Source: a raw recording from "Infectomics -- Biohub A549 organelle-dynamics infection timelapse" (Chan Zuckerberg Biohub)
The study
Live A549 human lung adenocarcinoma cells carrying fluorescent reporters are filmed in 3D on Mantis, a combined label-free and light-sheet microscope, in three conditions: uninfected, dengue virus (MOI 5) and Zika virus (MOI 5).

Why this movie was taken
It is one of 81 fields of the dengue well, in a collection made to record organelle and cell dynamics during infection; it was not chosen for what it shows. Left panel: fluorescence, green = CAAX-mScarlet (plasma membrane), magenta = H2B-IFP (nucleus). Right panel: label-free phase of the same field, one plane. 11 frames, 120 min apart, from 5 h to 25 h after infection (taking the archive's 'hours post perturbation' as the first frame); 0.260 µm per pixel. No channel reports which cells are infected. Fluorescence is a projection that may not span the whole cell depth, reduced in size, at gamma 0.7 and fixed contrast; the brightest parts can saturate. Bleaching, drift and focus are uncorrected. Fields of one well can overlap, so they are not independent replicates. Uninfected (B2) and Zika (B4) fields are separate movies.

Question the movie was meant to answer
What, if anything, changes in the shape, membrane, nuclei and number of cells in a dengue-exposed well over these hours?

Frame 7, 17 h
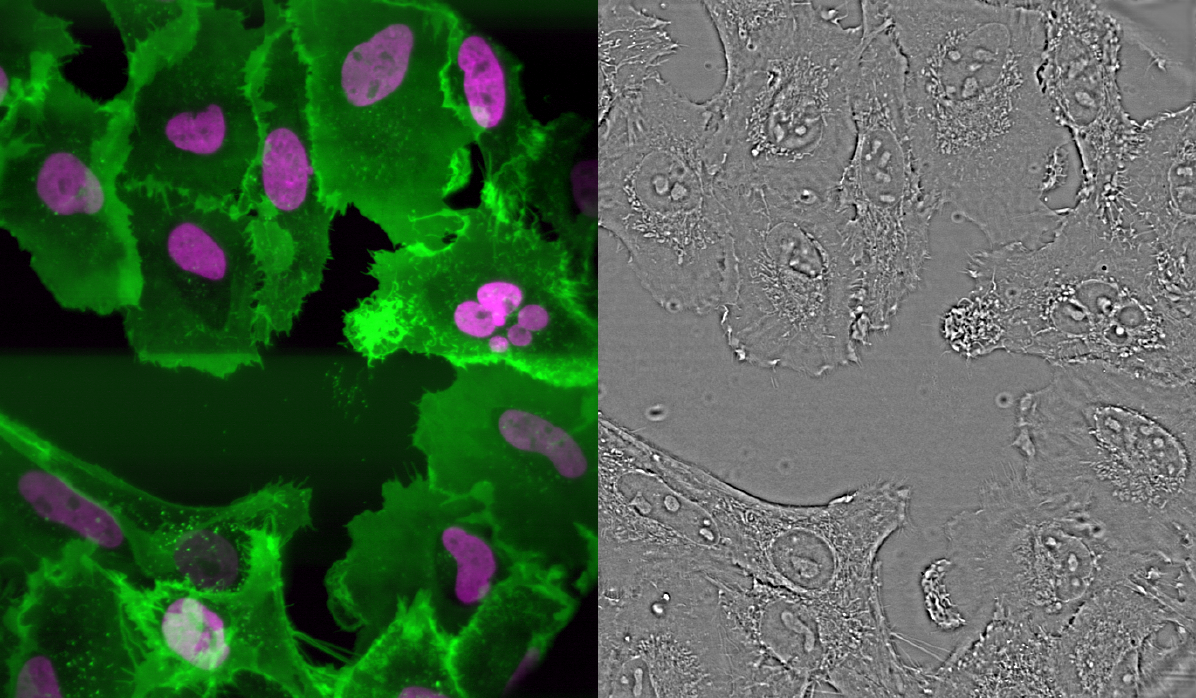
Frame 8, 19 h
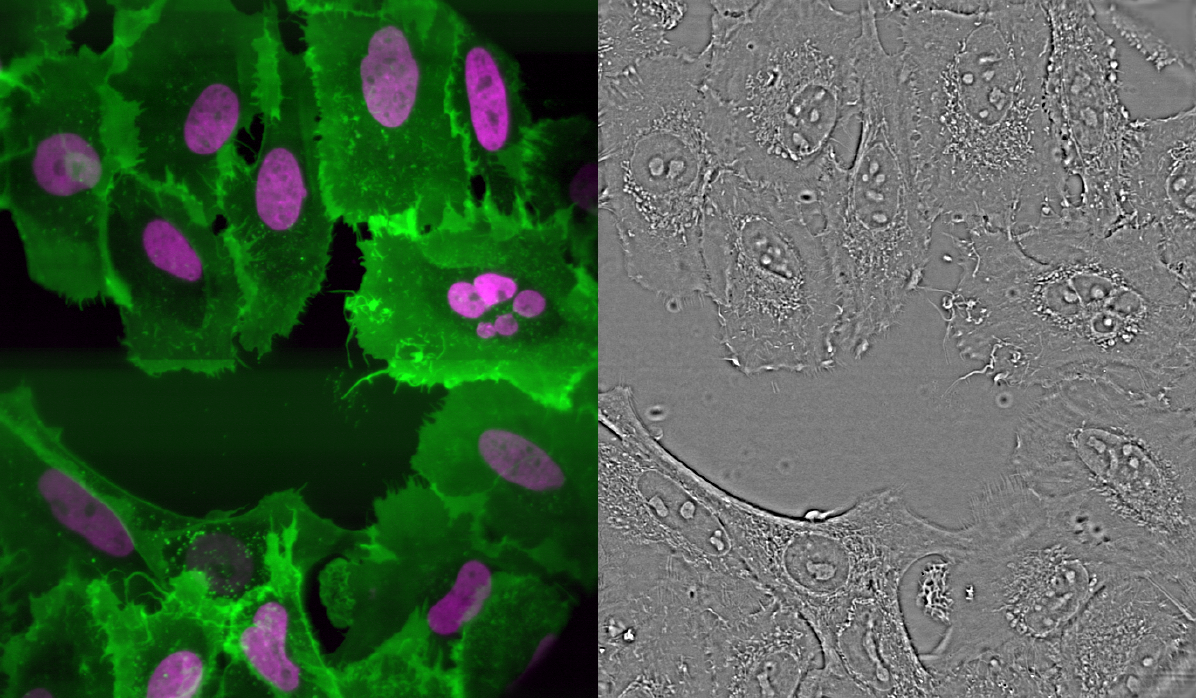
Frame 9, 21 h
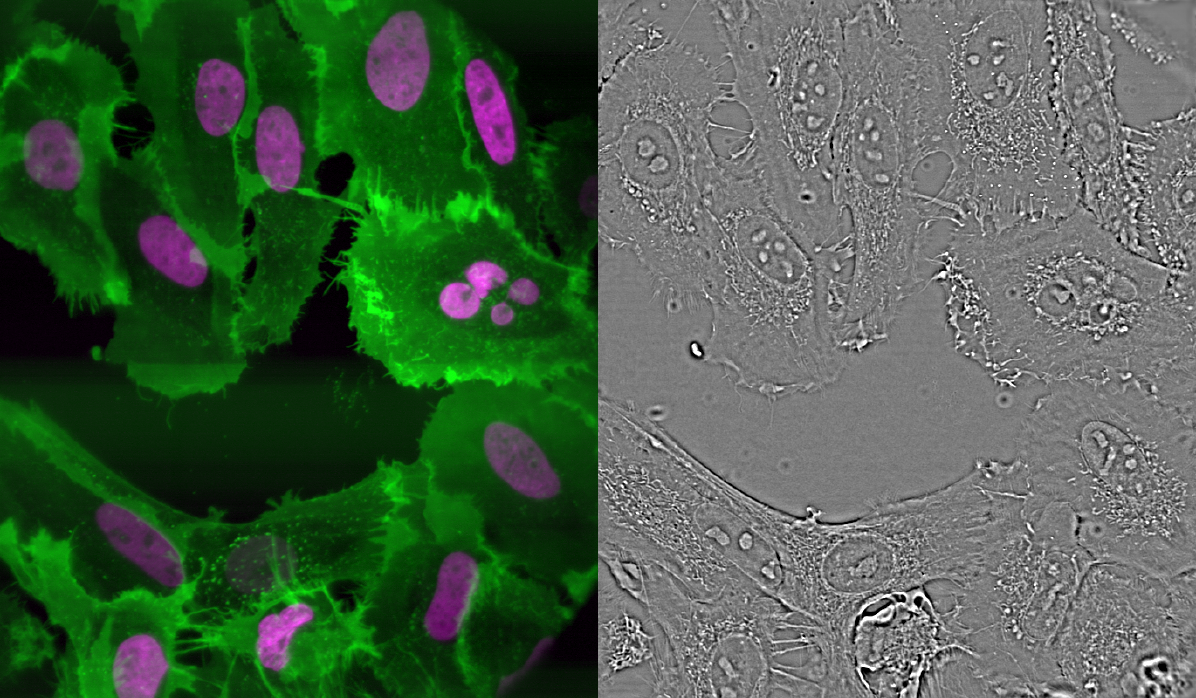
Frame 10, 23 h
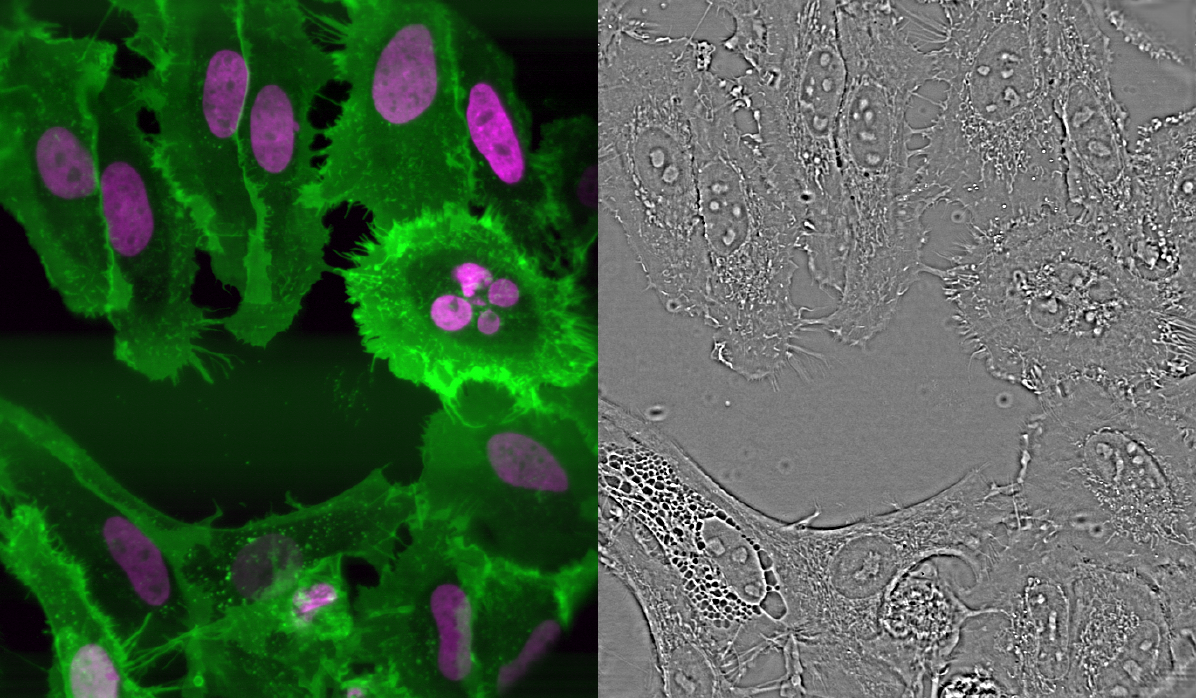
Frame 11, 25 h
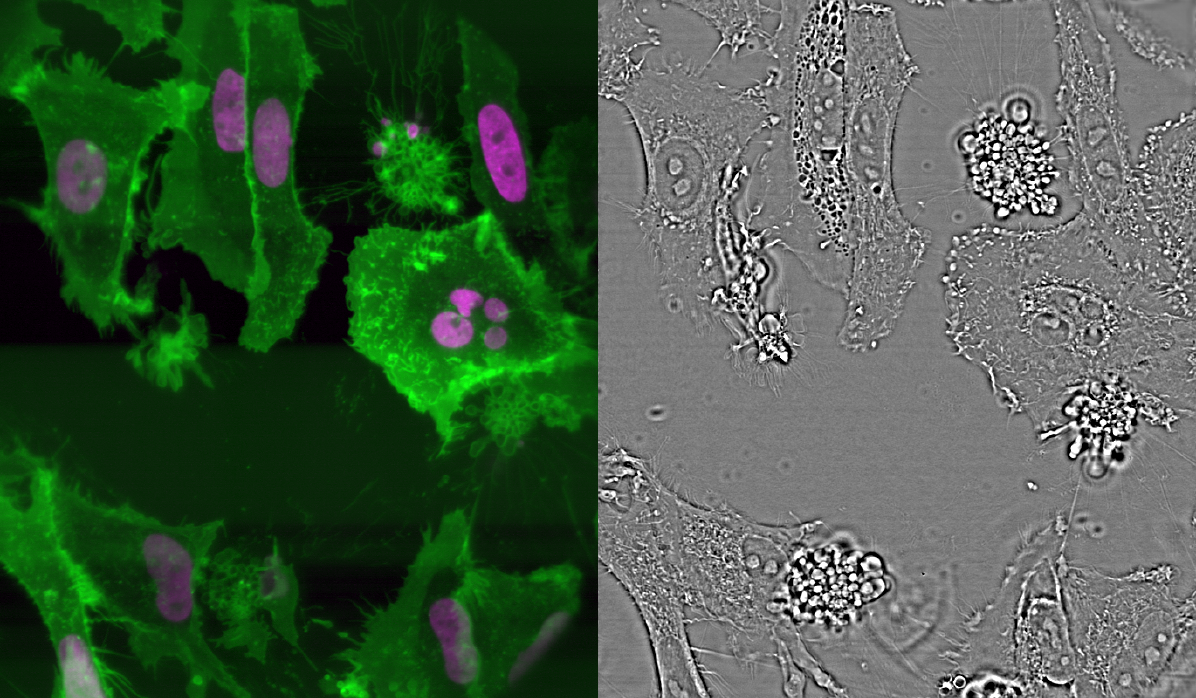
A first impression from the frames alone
Massive vacuolation fills one spread cell and largely clears within about 4 h, then a distant cell turns foamy while its close neighbour stays clear. Seen: the lower-left cell is granular at 21 h, packed with phase-visible vacuoles around a smooth nucleus at 23 h, and mostly clear but still spread at 25 h. At 25 h the upper daughter is foamy, and the foam stops at the long straight border it shares with its neighbour. Inference: the sharp border argues for a cell-autonomous trigger rather than a shared osmotic or medium change. The clearing argues that the swelling is a passing state and not necessarily terminal. Vacuolation linked to ER is known in Zika infection, but this rise and fall in a surviving cell in a dengue well is not explained by the background. CAAX does not clearly outline the vacuoles, so their origin is open.

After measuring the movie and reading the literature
Cell fills with vacuoles, then looks clear
In a dengue-exposed culture one spread cell was packed with bubble-like vacuoles at one two-hourly time point and looked nearly normal at the next, and a second cell turned foamy in the interval in which its sister died, while the cell touching it stayed largely clear.

What cannot be tested comes first: infection of these cells, the organelle that swells, clearing through the full depth, and survival beyond 25 h. The data hold one well per condition, one phase plane and no infection marker.

The observation itself holds. A spread cell at lower left has granular, filamentous cytoplasm at 19 and 21 h. At 23 h its perinuclear cytoplasm is packed with polyhedral, dark-lumened vacuoles pressing on the nucleus. At 25 h it is granular again and still spread. Compact dark profiles in a fixed box go 29, 133, 49, and dark area 6.0, 14.8, 6.8 per cent; the last count stays above the earlier 22-29. The nucleus is followed through, and a fixed debris mark shows stable focus and stage position. Foam hidden above, below or under an overlapping neighbour is not excluded; showing one plane could mimic clearing.

A second cell is foamy at 25 h, its count rising from 23 to 52, up to a straight border with a neighbour that reaches 8. The first reader did not note that its sister was lost, with debris in its place, in the same interval. Shared infection history or released material could explain both, so a cell-autonomous trigger is only partly supported. The sharp border does argue against a uniform osmotic or medium change.

In all, three strongly packed cells were seen, in two of three dengue fields. Only one could be followed further, and it cleared; the others first appear in the last frame. The Zika field has cells with larger vacuoles; in one the dark area rises from 5.9 to 13.4 per cent and falls to 8.3, a partial clearing. Two uninfected fields show none by eye, and the third dengue field shows none at 15-25 h. The largest local cluster is 56 and 67 in the two foamy dengue fields and at most 23 in uninfected ones, but whole-field counts do not separate conditions and the Zika maximum is only 27. Association with virus is therefore suggestive, not shown.

Flavivirus vacuolation is known: Zika vacuoles are ER-derived and end in paraptosis-like death, and dengue is listed as a vacuole inducer, presumably from ER. BK polyomavirus causes transient vacuolation, with a late wave beside lysed cells. What remains new is one dengue-well cell that filled and apparently emptied within four hours. I favour a direct effect of infection (about 40 per cent), with bystander vacuolation (25 per cent) as the main rival. The other 3D planes, fast filming with ER and endolysosomal markers, and antigen staining would decide.

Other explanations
1. Bystander vacuolation from a dying neighbour (25%). FOR: 1 of 2 foamy cells in the main field abuts the area where its sister died in that interval; the other's nucleus was 43-47 um from a rounding cell whose nucleus shrank from 2593 to 1473 px at 21-23 h; in 007008 foam lies near persistent dead material; BKPyV shows this pattern. AGAINST: other cells near debris, including the foamy cell's neighbour, do not foam. No distance statistics were done.
2. Macropinosome/lysosome swelling independent of virus (20%). FOR: drug-induced methuosis occurs in A549 (abstract). AGAINST: 0 of 2 uninfected fields; CAAX does not outline vacuoles, though vacuoles may lose this marker.
3. Light or osmotic disturbance (10%). AGAINST: sharp border between touching cells; controls without foam. Individual susceptibility remains possible.
4. Clearing only: foam outside the plane or under an overlapping cell at 25 h (20%). FOR: one plane is shown; a neighbour partly covers the cell. AGAINST: foam was at the nuclear plane at 23 h, and nucleus and granules are sharp at 25 h.
5. Clearing only: wrong cell (5%). AGAINST: nucleus continuity.

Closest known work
Nearest opened: PMC6971992 (passages), review citing Monel et al. 2017 (EMBO J, not opened): time-lapse and EM of ER-derived vacuoles in Zika-infected cells ending in paraptosis-like death. Same: massive vacuolation with a flavivirus. Differs: Zika, terminal, ER origin shown.
PMC5342458 (passages): dengue and West Nile induce vacuoles presumably from ER; separates transient from irreversible vacuolation and places viral cases mainly with the latter, with a transient first wave for SV40. Differs: no transient dengue case in the passages read.
PMC11581322 (passages): BK polyomavirus, transient endo-/lysosomal vacuolation, late wave in neighbours of lysed cells. Differs: DNA virus, renal cells, slower.
PMC8121593 (abstract): vacuoles in monocytic phagocytes with dengue. PMC9555206 (abstract): Zika paraptotic vacuoles in neural progenitors. PMC7508361 (abstract): caspase-independent effect in Zika-infected myoblasts. PMC9267113 (abstract): methuosis in A549.
Left as new: one cell in a dengue well filling and apparently emptying within less than 4 h.

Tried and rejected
Focus or drift as cause of clearing: debris mark unchanged. Wrong cell: nucleus tracked. Field-wide artefact: neighbour rises only slightly. Display: the phase filter gives bright and dark rims at all edges, but would not make packed polyhedra in one cell and spare its neighbour; single-plane excerpting could, however, mimic clearing, and the fluorescence projection could hide vacuole outlines.
Against my reading: whole-field counts do not separate conditions (uninfected 79-182; main 89-263; dengue 007008 123-330; Zika 80-273); debris gives local clusters up to 35 in 007008; the detector barely catches the large Zika vacuoles (27 versus 23 in uninfected), so Zika rests on eye. Zika clearing is partial: count 17, 21, 34, 33, 38, 28 and dark fraction 0.052, 0.059, 0.125, 0.127, 0.134, 0.083 at 15-25 h. Lower-left count remains raised at 25 h. Neighbour of the foamy daughter rises too.
Not done: other planes, remaining fields, death-distance statistics.

